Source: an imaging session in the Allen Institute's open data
# VIP cells that fade while the mouse runs on

VIP interneurons in visual cortex are known as cells that switch on when a mouse runs. In this mouse, watching a stream of flashed pictures for no reward, they did switch on at the start of a run. But most of that activity was gone within half a minute, although the mouse kept its speed and its pupil stayed wide. By the last seconds of a run the cells were no more active than at rest. They were not exhausted: the one time the pictures stopped in mid-run, they came back within three seconds and stayed active for five minutes.

Running also changed which cells did what. The population answered a missing picture in both the still and the running mouse, but largely different cells led the answer.

## The circuit and the experiment

VIP cells, named for the vasoactive intestinal peptide they make, are inhibitory neurons concentrated in the upper cortical layers. Other work shows that they inhibit somatostatin interneurons, which in turn inhibit pyramidal cells (Pfeffer et al., 2013). Active VIP cells can therefore lift a brake on the cortex. Somatostatin cells inhibit them in return. Locomotion activates VIP cells (Fu et al., 2014), whereas high-contrast patterns suppress many of them (Millman et al., 2020). Experience matters too: novel pictures excite them, while with familiar pictures they become active in the gaps between flashes and when a flash is left out (Garrett et al., 2020).

This session from the Allen Institute followed VIP cells 175 µm deep in the primary visual cortex of one adult male mouse, using the calcium indicator GCaMP6f. The mouse had been trained to report changes of picture, but on this day it only watched. The eight natural pictures belonged to its newer set, seen in four earlier sessions. For an hour a picture appeared for 0.25 s every 0.75 s. It changed 356 times and was omitted 174 times. Five minutes of grey screen came before and after, and a short film, shown ten times, closed the session.

Of 67 fluorescent profiles in the field, 37 were clear cell bodies, and these are the cells described here. The rest were faint or looked like fragments of dendrite, and on average they followed the same course. Activity is given as the percentage rise in fluorescence over baseline (ΔF/F), after subtracting the surrounding glow. A trace of screen light reaching the microscope confirmed the timing of the pictures to about one imaging frame, 32 ms.

The mouse ran for 36% of the hour, in ten complete runs lasting 57 to 390 s and an eleventh that outlasted the flashes. Between runs it sat still.

## The running signal fades long before the run ends

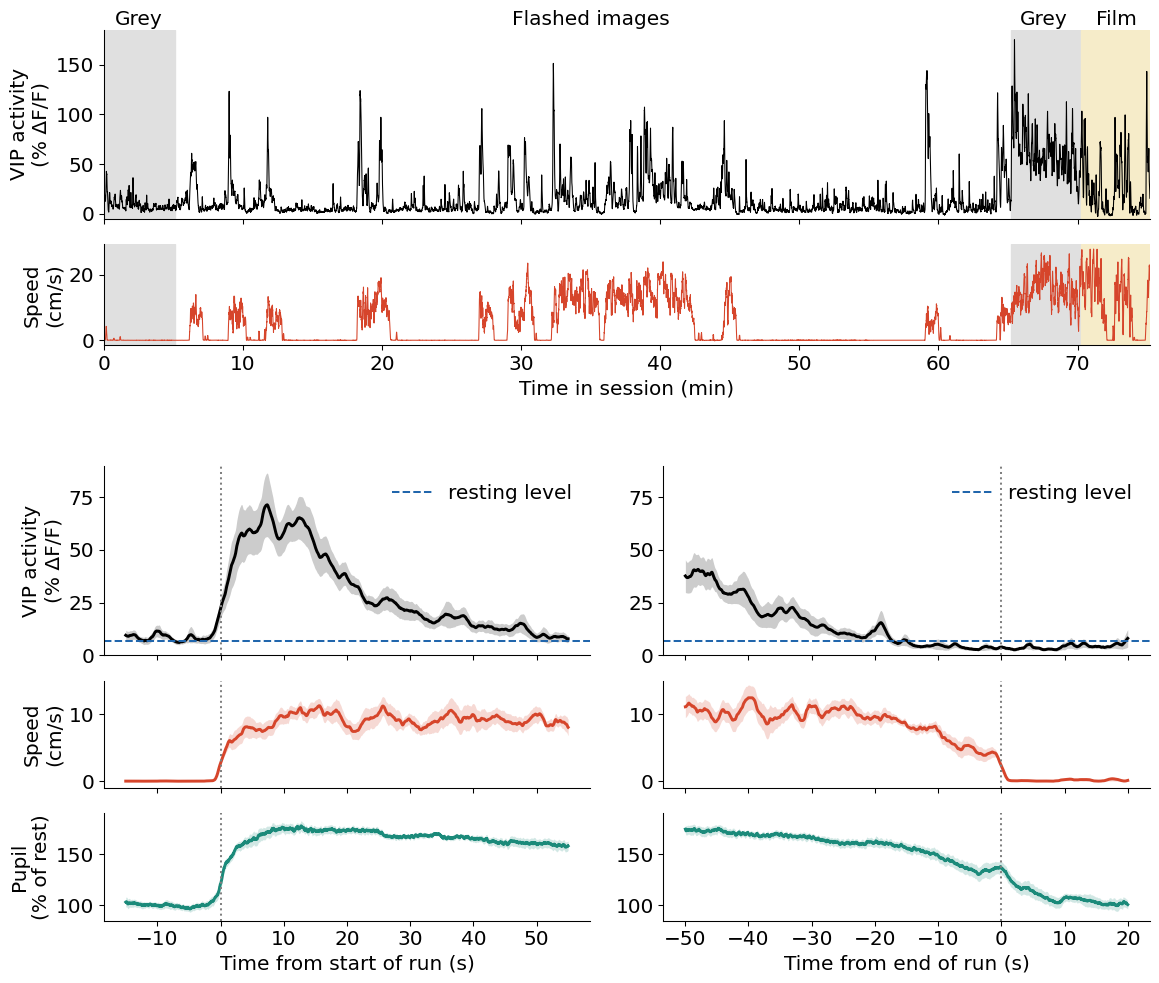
*Top: mean activity of the 37 cells and running speed through the session. Bottom: averages of ten runs, aligned to their start and their end. Bands are standard errors.*

At rest the cells averaged 7% ΔF/F. In the first 15 s of a run they averaged 58%, and 35 of the 37 rose above their resting level. The surge peaked about 7 s into the run and then decayed with a time constant of about 17 s, far slower than the indicator itself.

Between 30 and 45 s into the run, activity was down to 16%. All 37 cells had declined, and the population did so in nine of the ten runs. The exception began after a pause of only 21 s and had no opening surge. Behaviour changed little during the fade. Speed was 8.9 cm/s in the early period and 9.5 cm/s in the later one. The pupil widened to about 175% of its resting diameter and then eased only to 166%, although its small swings within a run did track the cells (median correlation 0.5).

The decline was not a one-way slide. Long runs contained fresh surges, which held their middle stretch at about 20%, three times the resting level. By the last 15 s of a run the cells were down to about 5%, no more than at rest. The mouse was slowing by then, but it still moved at 7 cm/s with its pupil at 147%. In each of the four runs longer than two minutes, the closing 15 s ranked among the quietest tenth of the run.

Bleaching cannot explain a surge that returned run after run, and the surge was about as large at slow speeds as at fast ones. Brain movement was small, nearly always under 3 µm in the imaging plane. Eleven neighbouring cells became lastingly brighter about 38 minutes into the session, probably for optical reasons, but the fade was the same without them.

The time course suggests an input that marks the entry into an active state. In other mice, noradrenergic axons in cortex are most active at the start of walking and are back near baseline by its end, while cholinergic axons and the pupil stay high throughout (Reimer et al., 2016). These VIP cells resembled the noradrenergic pattern. That is only a resemblance, because no transmitter was measured, and the next finding shows that a fading input is unlikely to be the whole explanation.

## Ending the flashes releases the cells

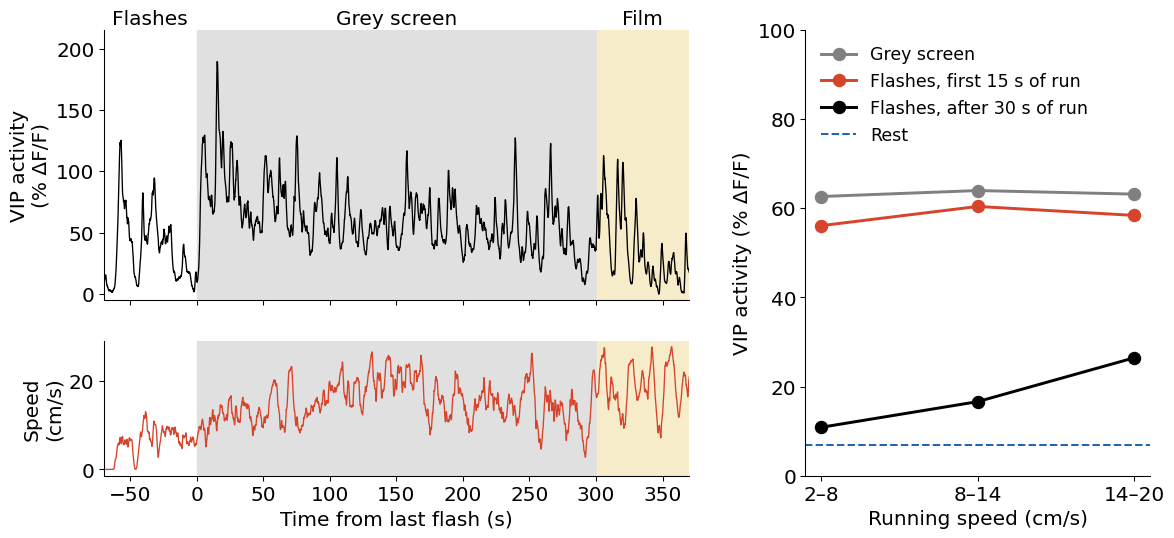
*Left: the flashes end in the middle of a run. Right: mean activity at matched running speeds.*

The last run began about a minute before the flashes ended, and its surge was already fading. Then the screen stayed grey. The cells climbed halfway to a new level in 2.3 s. Their mean activity went from 28% in the preceding 30 s to 96% in the following 30 s, and 36 of 37 cells rose. This step was about twice the largest comparable step in mid-run during the flashes. The pupil changed by about 1%.

Activity then declined only slowly, averaging 62% over five minutes of running and still 44% in the last minute. The mouse did speed up, but speed does not account for the difference. At 8 to 14 cm/s the cells averaged 64% on the grey screen, 60% early in a run with flashes, and 17% later in a run with flashes. The pupil was unusually wide in this run, near 200%, but prolonged running with flashes gave only about 30% ΔF/F even when it was almost as wide.

A grey screen alone did little. During the opening grey period, when the mouse sat still, the cells averaged 8%, nearly the same as at rest with flashes. Activity was highest and most sustained when running and an empty screen came together.

A plausible mechanism is a contest between drive related to running and inhibition recruited by the pictures, perhaps through somatostatin cells. Early in a run the drive wins. Later the pictures win, and removing them uncovers the drive that remains. Two things limit this reading. The transition happened only once, and the end of an hour-long rhythm may itself have been alerting. Also, the film did not shut the cells down. They averaged 56% during its first showing and 23% in the second, at a similar speed, and a later run held them above 40% for two more showings.

## Different cells lead the response to a missing picture at rest and during running

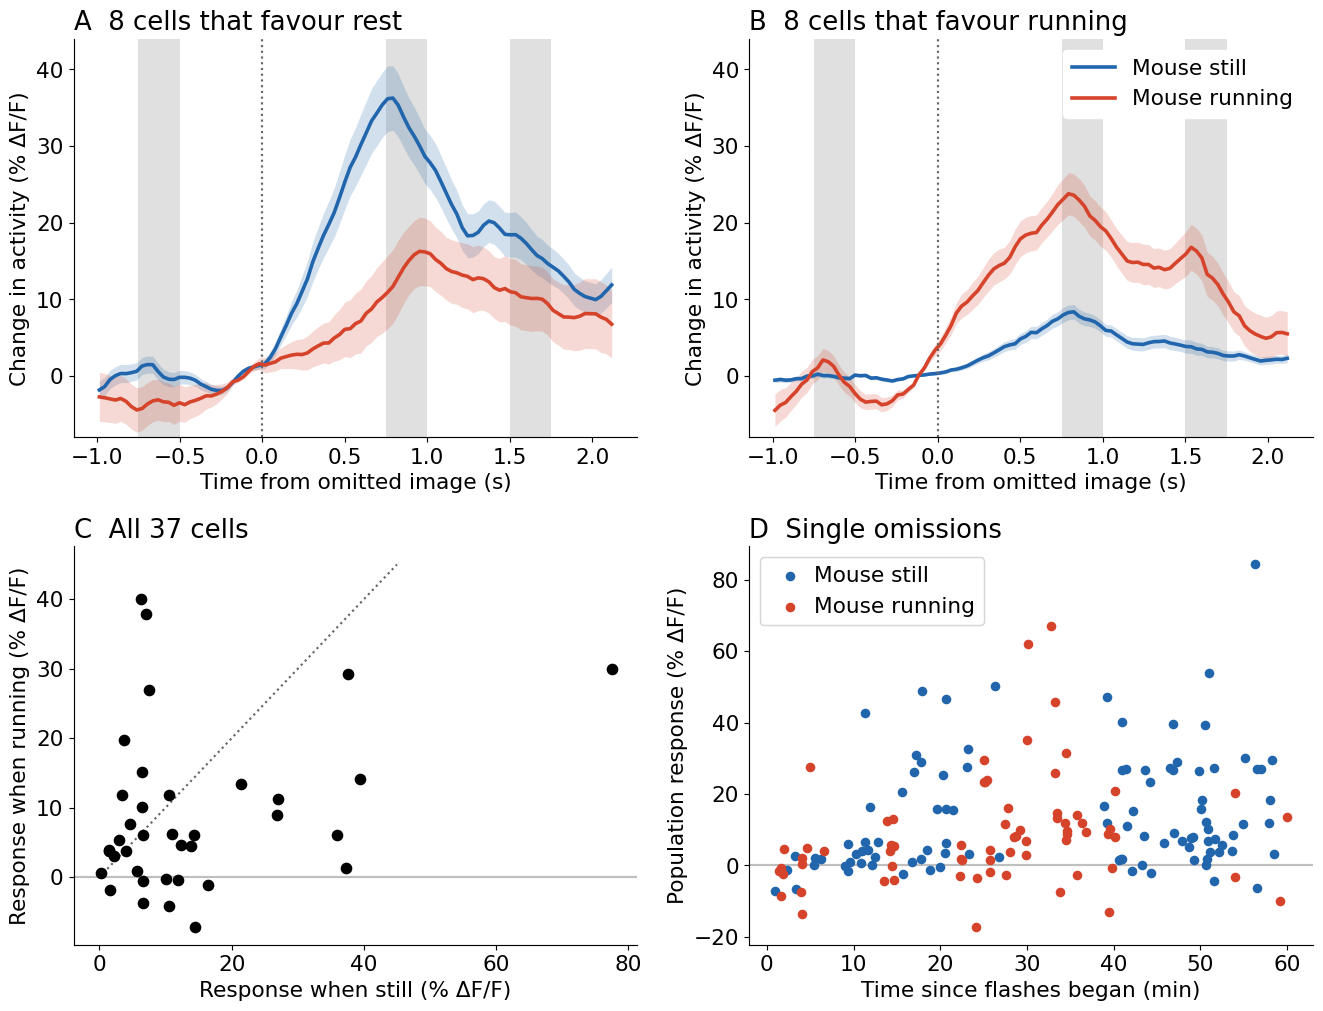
*A and B: two groups of cells, shown on omissions not used to choose them. Grey bars are pictures. C: the omission response of each cell in the two states. D: the population response to each omission through the hour.*

When a flash was omitted, VIP activity rose until the next picture arrived. In the still mouse it departed from its usual course about 0.1 s after the picture was due. The rise averaged 14% over 101 omissions and was reliable in 36 of 37 cells. In the running mouse it averaged 10% over 69 omissions and was reliable in 24 cells, all of which also responded at rest. Omissions did not change running speed.

This is the pattern described for familiar pictures, but it was missing at first. The 23 omissions in the first ten minutes of flashes added nothing (0 ± 2%), whereas later ones added 14% (panel D). Despite four earlier sessions with these pictures, the response built up within the hour, perhaps as the circuit adapted to the stream.

The similar averages in the two states hid a change of leading cells. The eight that most favoured rest rose by 32% when the mouse was still and by 9% when it ran. The eight that most favoured running rose by 7% and 20%. The groups are the ends of a continuum, and a few cells responded strongly in both states.

The pattern of responses across cells was highly repeatable within a state, with correlations of 0.95 at rest and 0.78 during running. Between states the correlation was only 0.24, or 0.45 leaving out the first 30 s of runs. Each state kept its own pattern from the first half of the hour to the second, so drift does not explain the difference.

In each state, omissions mostly raised the cells that were already most active (rank correlations of 0.8 at rest and 0.6 during running). One signal acting on differently excitable cells could therefore produce both patterns. During running, the cells that answered omissions were also the ones most active later on the grey screen (0.80, against 0.19 for the omission responses at rest). An omission during running thus looks like the first second of the release described above. Consistent with this, the 16 omissions in the first 30 s of a run, when the cells were already very active, added nothing (0 ± 3%), whereas those later in a run added 12 ± 2%.

At rest, an omission carried the population to 22%, well above the 8% it held on the opening grey screen. That could be a rebound from repeated inhibition or a signal of broken expectation. It could also reflect a slow change in the cells, since the still mouse saw steady grey only at the start, and the earliest omissions also left them at 8%. Molecular subtypes of cortical interneurons differ in how they follow brain state (Bugeon et al., 2022). It is a reasonable guess, untested here, that the cells favouring rest and those favouring running belong to different subtypes.

## In the still mouse, cells burst together at a fixed delay

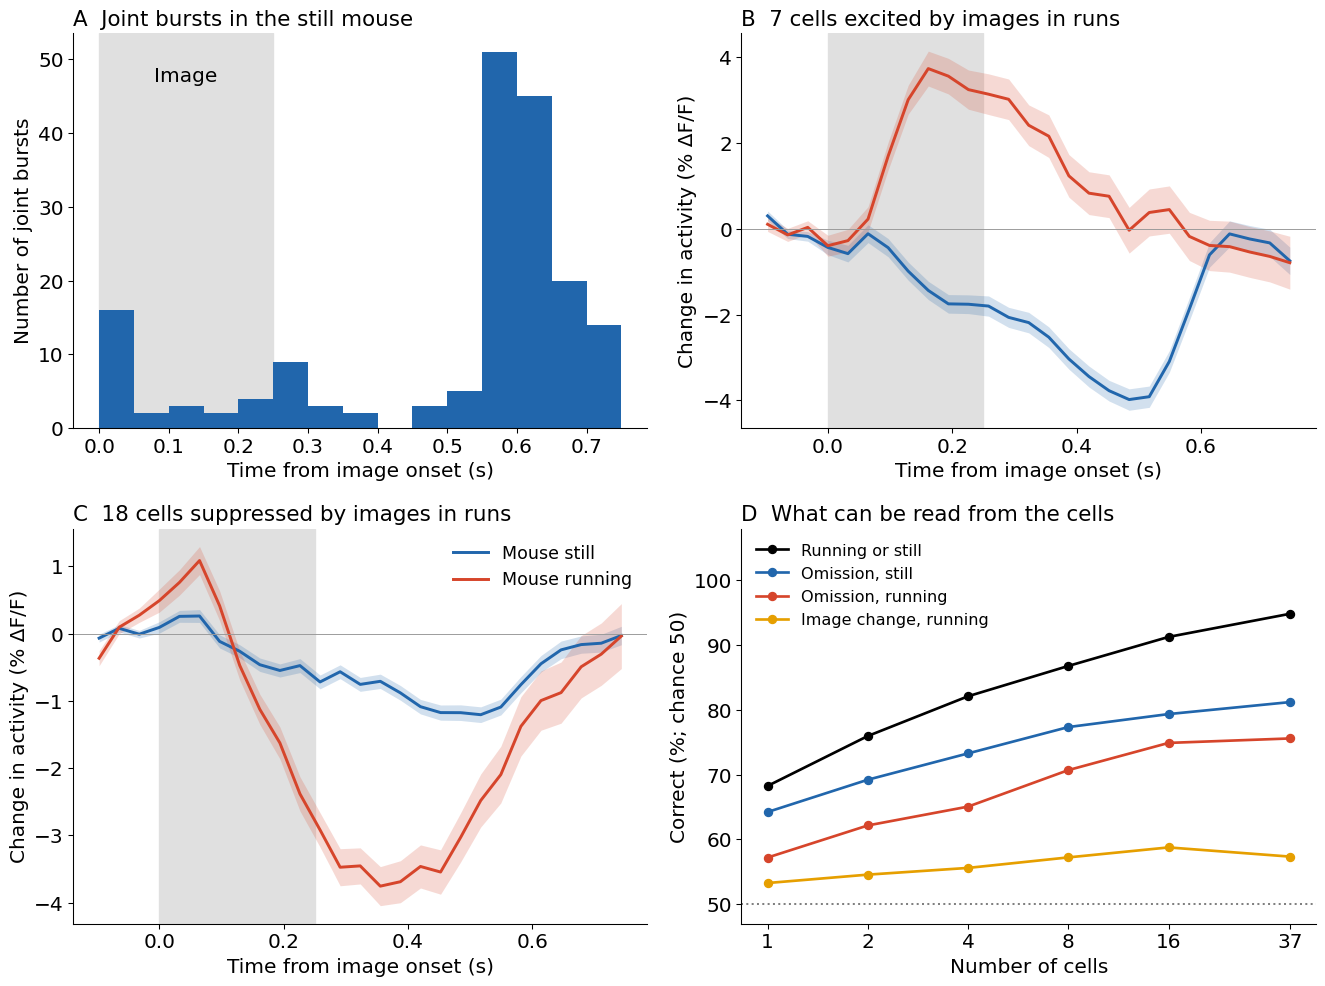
*A: timing of joint bursts within the flash cycle. B and C: responses to repeated pictures, shown on trials not used to choose the cells. D: accuracy of reading events and behaviour from randomly chosen cells, on held-out parts of the session.*

In the still mouse no cell showed a net rise just after a repeated picture, and 27 showed a fall. Activity returned in the gap, but not as a smooth ramp. It stepped up abruptly about 0.3 s after the picture disappeared.

The largest of these steps were joint bursts, in which about ten of the 37 cells rose together and the population mean jumped by 13% in little more than a tenth of a second. They occurred in about 7% of ordinary flash cycles. Of 179 bursts, 54% fell between 0.55 and 0.65 s after picture onset, a window that covers only 13% of the cycle (panel A). During running, abrupt rises showed no preference for this window, with 13% falling in it.

The bursts were not startles. Neither the wheel nor the brain moved with them, and they favoured low arousal. They occurred in 11% of cycles when the resting pupil was smallest, and in 4 to 5% when it was largest.

Mouse visual cortex can answer a stimulus with a 3 to 5 Hz oscillation (Einstein et al., 2017), a rhythm that has been tied to the loop between thalamus and cortex (Nestvogel and McCormick, 2022). A synchronous rebound in that loop would suit the delay, although reports differ on whether the rhythm favours low arousal. If this guess is right, some VIP activity that seems to anticipate the next picture is an echo of the previous one. Because the timing of the flashes never varied, the session cannot settle the matter.

## Running lets pictures excite a minority of cells

During running the population split. Repeated pictures suppressed 18 cells, which climbed through each gap and dropped about 0.1 s after the next picture appeared (panel C). But they excited ten others, most of which declined after the same pictures at rest. In the seven clearest cases, tested on separate trials, the response went from −1.5% at rest to +2.8% during running, with a peak about 0.16 s after picture onset (panel B). Part of the decline at rest is the decay of the preceding burst, so the firm result is that excitation appears with running. It faded with the surge, from 5% in the first 30 s of a run to about 1% afterwards.

The excited cells had similar tastes. At least seven of the ten preferred the same picture, which raised the group by 6% during running and did not excite it at rest. Across the population, 19 cells distinguished among the pictures during running, against six at rest. A change of picture added 2.5% to the population response during running, when matched moments without a change added nothing. At rest it added under 1%, about as much as such moments.

Excitation by pictures, usually associated with novelty, was therefore present in about a quarter of the cells, but only in an active animal. Pictures probably deliver both excitation, from nearby pyramidal cells, and inhibition to each VIP cell, and running tips the balance in some of them. A shared favourite is what one would expect if these cells pool input from the same patch of cortex, which sees the same part of each picture.

## The population says much about state and little about the picture

From 0.75 s of activity, one randomly chosen cell told running from stillness with 68% accuracy, where chance is 50%. Four cells reached 82%, sixteen reached 91% and all 37 reached 95% (panel D), though slight shifts of focus during running may contribute. The fade did not erase this information straight away: 30 to 45 s into a run, the pattern across cells was still read as running 95% of the time. In the last 15 s of a run that fell to about half.

A single omission in the still mouse could be detected with 64% accuracy from one cell, 77% from eight and 81% from all. During running the whole population reached 76%. Picture changes were barely readable, at 57% during running and near chance at rest. All 37 cells together named which of the eight pictures was on the screen 22% of the time during running and 16% at rest, against a chance level of 12.5%. The film evoked a repeatable time course in 27 cells, but a weak one, with a median correlation of 0.14 between showings.

Every cell body responded to flashes or omissions in at least one state. Silent cells are hard to find in such images, however, so this need not hold for all VIP cells.

Shared input is the likely reason that adding cells helped so little with omissions. The cells fluctuated together across the whole field, and somewhat more so with their neighbours. During running on the grey screen, fast fluctuations correlated at 0.23 for pairs 30 to 100 µm apart and at 0.13 for pairs more than 200 µm apart.

## What this suggests about the circuit

These results come from 37 cells in one mouse on one day, and neither somatostatin cells nor pyramidal cells were recorded. Within those limits, speed and pupil size were not enough to say what VIP cells were doing. At the same speed their activity differed nearly fourfold, depending on how long the run had lasted and whether pictures were flashing.

If these cells disinhibit the cortex as other work indicates, they would do so most at the start of a run and when a running animal has little to see. Near the end of a run, with the same unrewarded pictures still flashing, they would do so no more than at rest. The state of the animal would also decide which VIP cells act most when a picture goes missing, and so perhaps which parts of the local circuit are released.

